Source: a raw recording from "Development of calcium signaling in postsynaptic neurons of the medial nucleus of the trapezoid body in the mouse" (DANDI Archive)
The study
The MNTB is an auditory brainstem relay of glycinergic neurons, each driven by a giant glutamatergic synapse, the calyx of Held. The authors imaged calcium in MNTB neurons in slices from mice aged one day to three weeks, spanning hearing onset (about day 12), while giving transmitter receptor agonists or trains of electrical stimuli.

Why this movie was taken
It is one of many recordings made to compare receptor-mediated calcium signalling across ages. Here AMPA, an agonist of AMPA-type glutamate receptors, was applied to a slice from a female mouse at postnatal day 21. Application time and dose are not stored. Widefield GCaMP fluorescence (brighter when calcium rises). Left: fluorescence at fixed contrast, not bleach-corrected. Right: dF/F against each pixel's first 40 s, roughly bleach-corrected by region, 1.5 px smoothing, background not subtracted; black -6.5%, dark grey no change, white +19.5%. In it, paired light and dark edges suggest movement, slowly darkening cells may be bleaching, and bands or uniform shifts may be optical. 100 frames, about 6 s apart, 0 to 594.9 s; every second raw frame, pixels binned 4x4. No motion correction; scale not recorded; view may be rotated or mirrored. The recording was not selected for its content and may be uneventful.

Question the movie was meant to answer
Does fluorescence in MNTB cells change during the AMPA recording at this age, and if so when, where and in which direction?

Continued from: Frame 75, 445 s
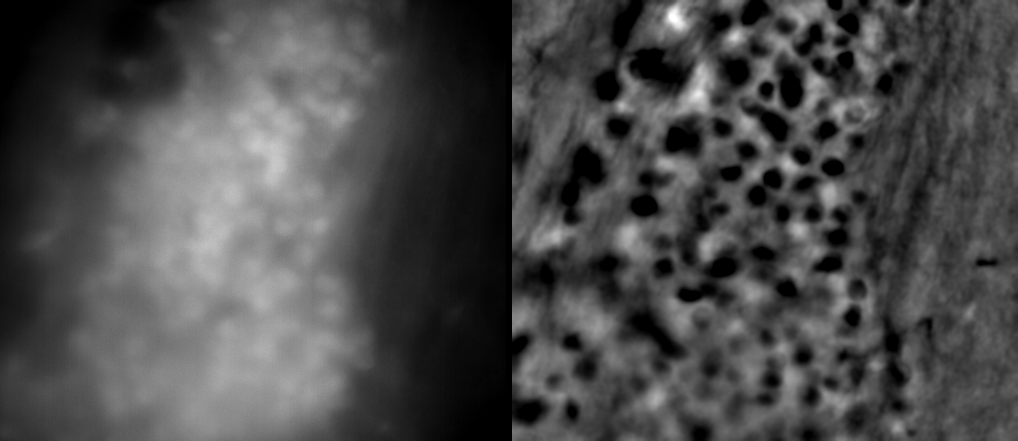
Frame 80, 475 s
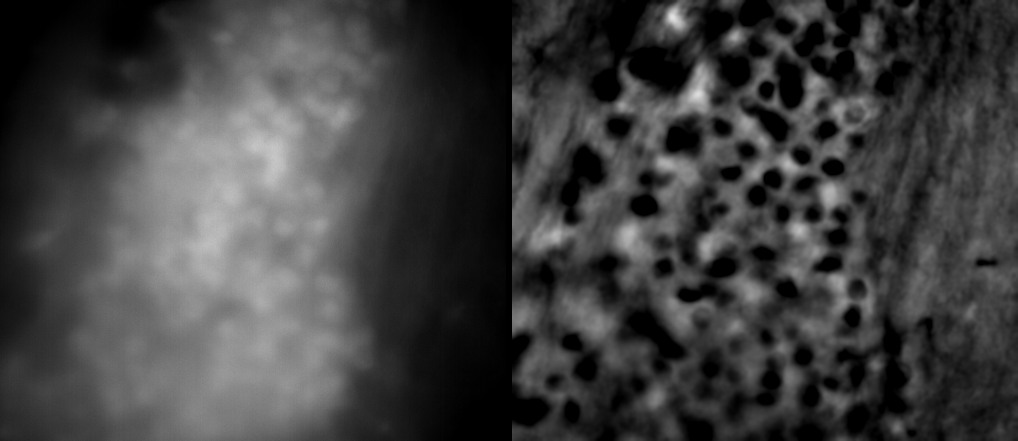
The MNTB neurons did not visibly change their calcium between 445 and 475 s: no soma brightens and decays, and no group rises together. Until 469 s the dark somata and the brighter patches between them keep their places and contrast, so the tissue remains nearly still.

The drop at 475 s, strongest toward both ends, comes within one frame and includes cell-poor fibre tissue, so it is probably the recurring optical dimming, not calcium clearance. The oblique band looks wider only in that frame, so this is no evidence of further local change.

The ring-like profile at the nucleus edge has now held for over 90 s. GCaMP is commonly excluded from cell nuclei, so an unresponsive neuron shifted into focus could look like this; a small sustained calcium elevation is less likely but possible. The dark somata do not recover, as expected from lasting defocus or bleaching, though lowered calcium could also persist.

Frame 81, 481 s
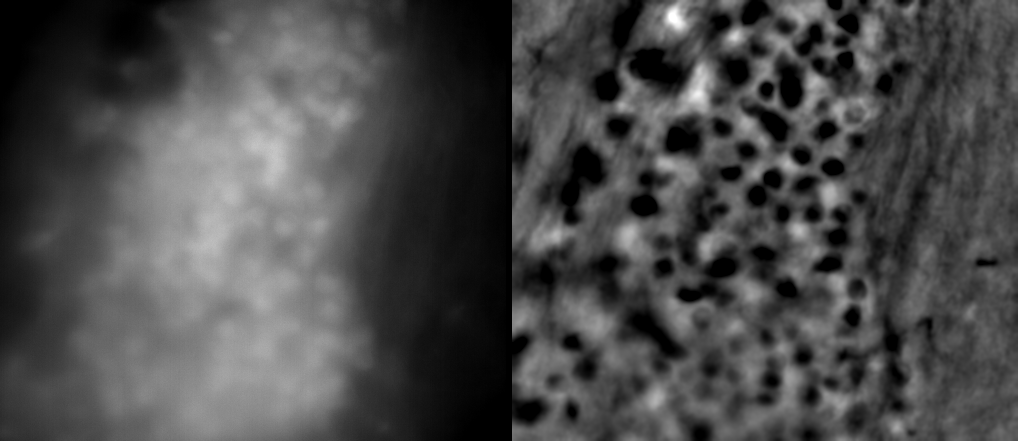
The MNTB neurons did not visibly change their calcium between 475 and 481 s. Fluorescence lifts broadly toward both ends of the nucleus, and the cell-poor fibre tissue beside those ends lifts with it, within one frame. That reverses the drop at 475 s, so the drop was most likely optical and not calcium leaving the cytoplasm. Some dark somata in the blurrier half look smaller and paler, and the oblique band narrows again, but they do so together with the haze around them, so this isn't calcium recovering in individual cells.

In the middle of the nucleus, where the optical change is smallest, dark somata, bright patches and the faint ring-shaped profiles keep their places and contrast. No soma there brightens on its own, so the neurons that rose together at 156-186 s remain at their recovered level, although a weak or slow change could be hidden.

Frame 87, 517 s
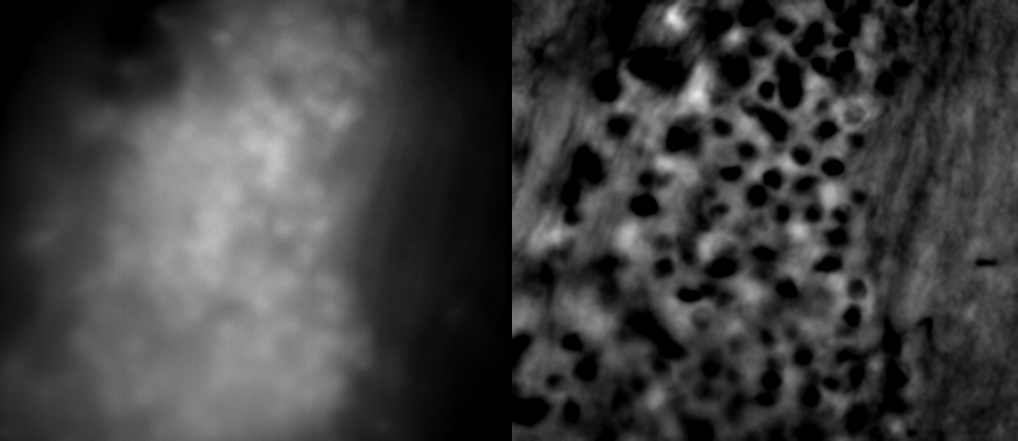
The MNTB neurons did not visibly change their calcium between 481 and 517 s: no soma brightens and decays, and no group rises together. Until 511 s the dark somata, the bright patches beside them and the ring-like profile at the nucleus edge, now steady for over two minutes, keep their places and contrast. Repeated firing in single cells would probably have made some of them fluctuate, so these look more like displaced, quiet structures, though a constant calcium level is also possible.

The abrupt darkening at 517 s, strongest toward both ends, also crosses the cell-poor fibre tissue, so it is probably the recurring optical dimming. Somata at the blurrier end and the oblique band look darker and larger in that frame only, while the middle of the nucleus barely changes; this is not evidence of calcium clearance. The quiet follows a completed response, so it fits neurons back at rest after AMPA has left or its receptors have desensitised.

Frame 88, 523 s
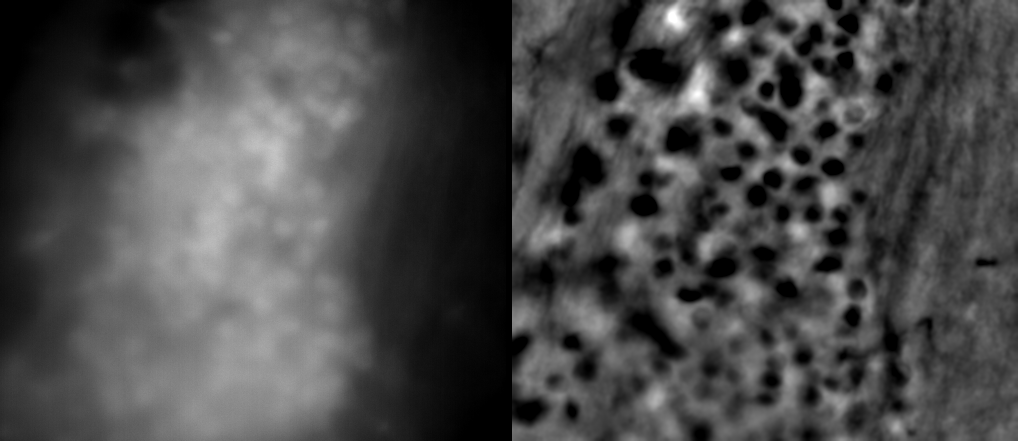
The MNTB neurons did not visibly change their calcium between 517 and 523 s. The darkening at 517 s reverses within one frame, and somata, the haze between them and the cell-poor fibre tissue toward the ends lift together, so it was most likely optical and not calcium clearance. Somata at the blurrier end look smaller and paler again and the oblique band narrows, but this follows the shared lift and doesn't show calcium recovering in individual cells.

In the middle of the nucleus, dark somata, bright patches and ring-shaped profiles keep their places and contrast. The band's dark core also remains, which still suits a lasting structural or focus change. No neuron brightens independently of its surroundings, so there is no sign of renewed calcium entry more than five minutes after the shared response ended. A weak or steady effect remains possible.

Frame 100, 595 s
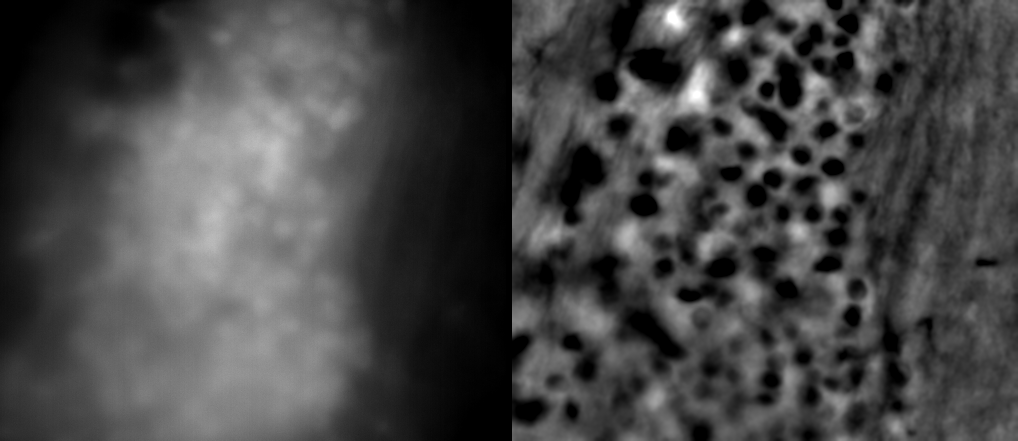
The MNTB neurons did not visibly change their calcium between 523 and 595 s. Dark somata, the bright patches between them and the ring-like profiles keep their places and shapes; no soma brightens and decays, and no group rises together. A one-frame dimming toward both ends at 541 s includes fibre tissue, and a dip of about 1% at 577-583 s covers the nucleus evenly, so both are probably optical.

Over the whole recording, two processes overlap. Many neurons take part in one calcium response, which starts at about 150 s, peaks near 180 s and is half gone by about 210 s; a few cells of the blurrier half follow at 204-222 s. Beneath it, somatic signals fall steadily as the nucleus loses about two-thirds of its sharpness, fastest around 240-260 s, with bleaching added. The dark somata that dominate the final dF/F therefore mostly mark lost focus and not lowered calcium, though a small fall can't be excluded.

Such a brief, shared response is what AMPA should evoke if day-21 neurons still admit calcium when depolarised. Strong potassium conductances or desensitisation may keep it modest. Application time and dose aren't stored, so AMPA as the cause is inferred from its timing and extent.

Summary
Each MNTB neuron is normally driven by one calyx of Held: glutamate opens fast AMPA receptors, the neuron fires and releases glycine. Bath AMPA should bypass the calyx, depolarise the cells and admit calcium through voltage-gated channels, against pumps, exchangers and buffers. Here the neurons begin at rest, with dozens of somata glowing with GCaMP, and slowly lose focus from the first frames. At 138-144 s a soma near the nucleus edge and an isolated cell in the fibre tissue brighten first. From about 150 s most neurons in the better-focused two-thirds of the nucleus rise together, peak near 180 s about 10% above their earlier level, fall halfway by about 210 s and nearly recover by 228-240 s. About half a dozen somata in the blurrier half brighten late, at 204-222 s. Focus then worsens quickly at about 240-260 s. After that, two single cells brighten briefly by 300 s, but no shared rise returns up to 595 s.

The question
Yes, fluorescence in MNTB cells changes. It rises across most of the better-focused nucleus: onset 150-156 s, peak near 180 s, half gone by about 210 s (compare 144, 156, 180, 204 and 228 s). About 60 of 100 measurable somata gain more than 5%, the strongest 15-19%. Calcium is the best explanation: sharpness is constant during the rise, dark somata stay in place, and the fibre tissue has already returned to its starting level when the nucleus peaks. A preceding brief lift, strongest in dF/F in cell-poor tissue at 144-156 s, is probably optical and adds to the early rise. The slow downward trend before and after is mostly defocus and bleaching. AMPA is the likely cause, since somata in two other AMPA recordings (a male at day 21 and a female at day 14) also rise from about 160-180 s. But without application time, dose or an antagonist this remains an inference. Blurred cells may be underestimated.

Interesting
1. Day-21 neurons show a shared, modest and transient calcium rise, lasting roughly a minute. I'm fairly confident that it is calcium, less so of its route. It may end because AMPA washes out, receptors desensitise or calcium channels inactivate. An AMPA-receptor blocker, then tetrodotoxin and calcium-channel blockers, then cyclothiazide to prevent desensitisation, would separate these.

2. Cells in the blurrier half respond weakly and up to a minute later than the rest. Slower drug access or depth seems likeliest, with low to moderate confidence; a gradient in excitability across the nucleus is another possibility. Reversing the flow direction, or uncaging glutamate evenly, should abolish a delay caused by access but not one intrinsic to the cells.

3. An isolated cell in the fibre tissue, with a dim nucleus and a thin process, starts to rise at about 144 s and stays raised longer than most MNTB somata. It may be a displaced neuron or a glial cell with its own AMPA receptors. Confidence that it responds is moderate, since it was also drifting into focus. Labelling with neuronal and glial markers after imaging would identify it.

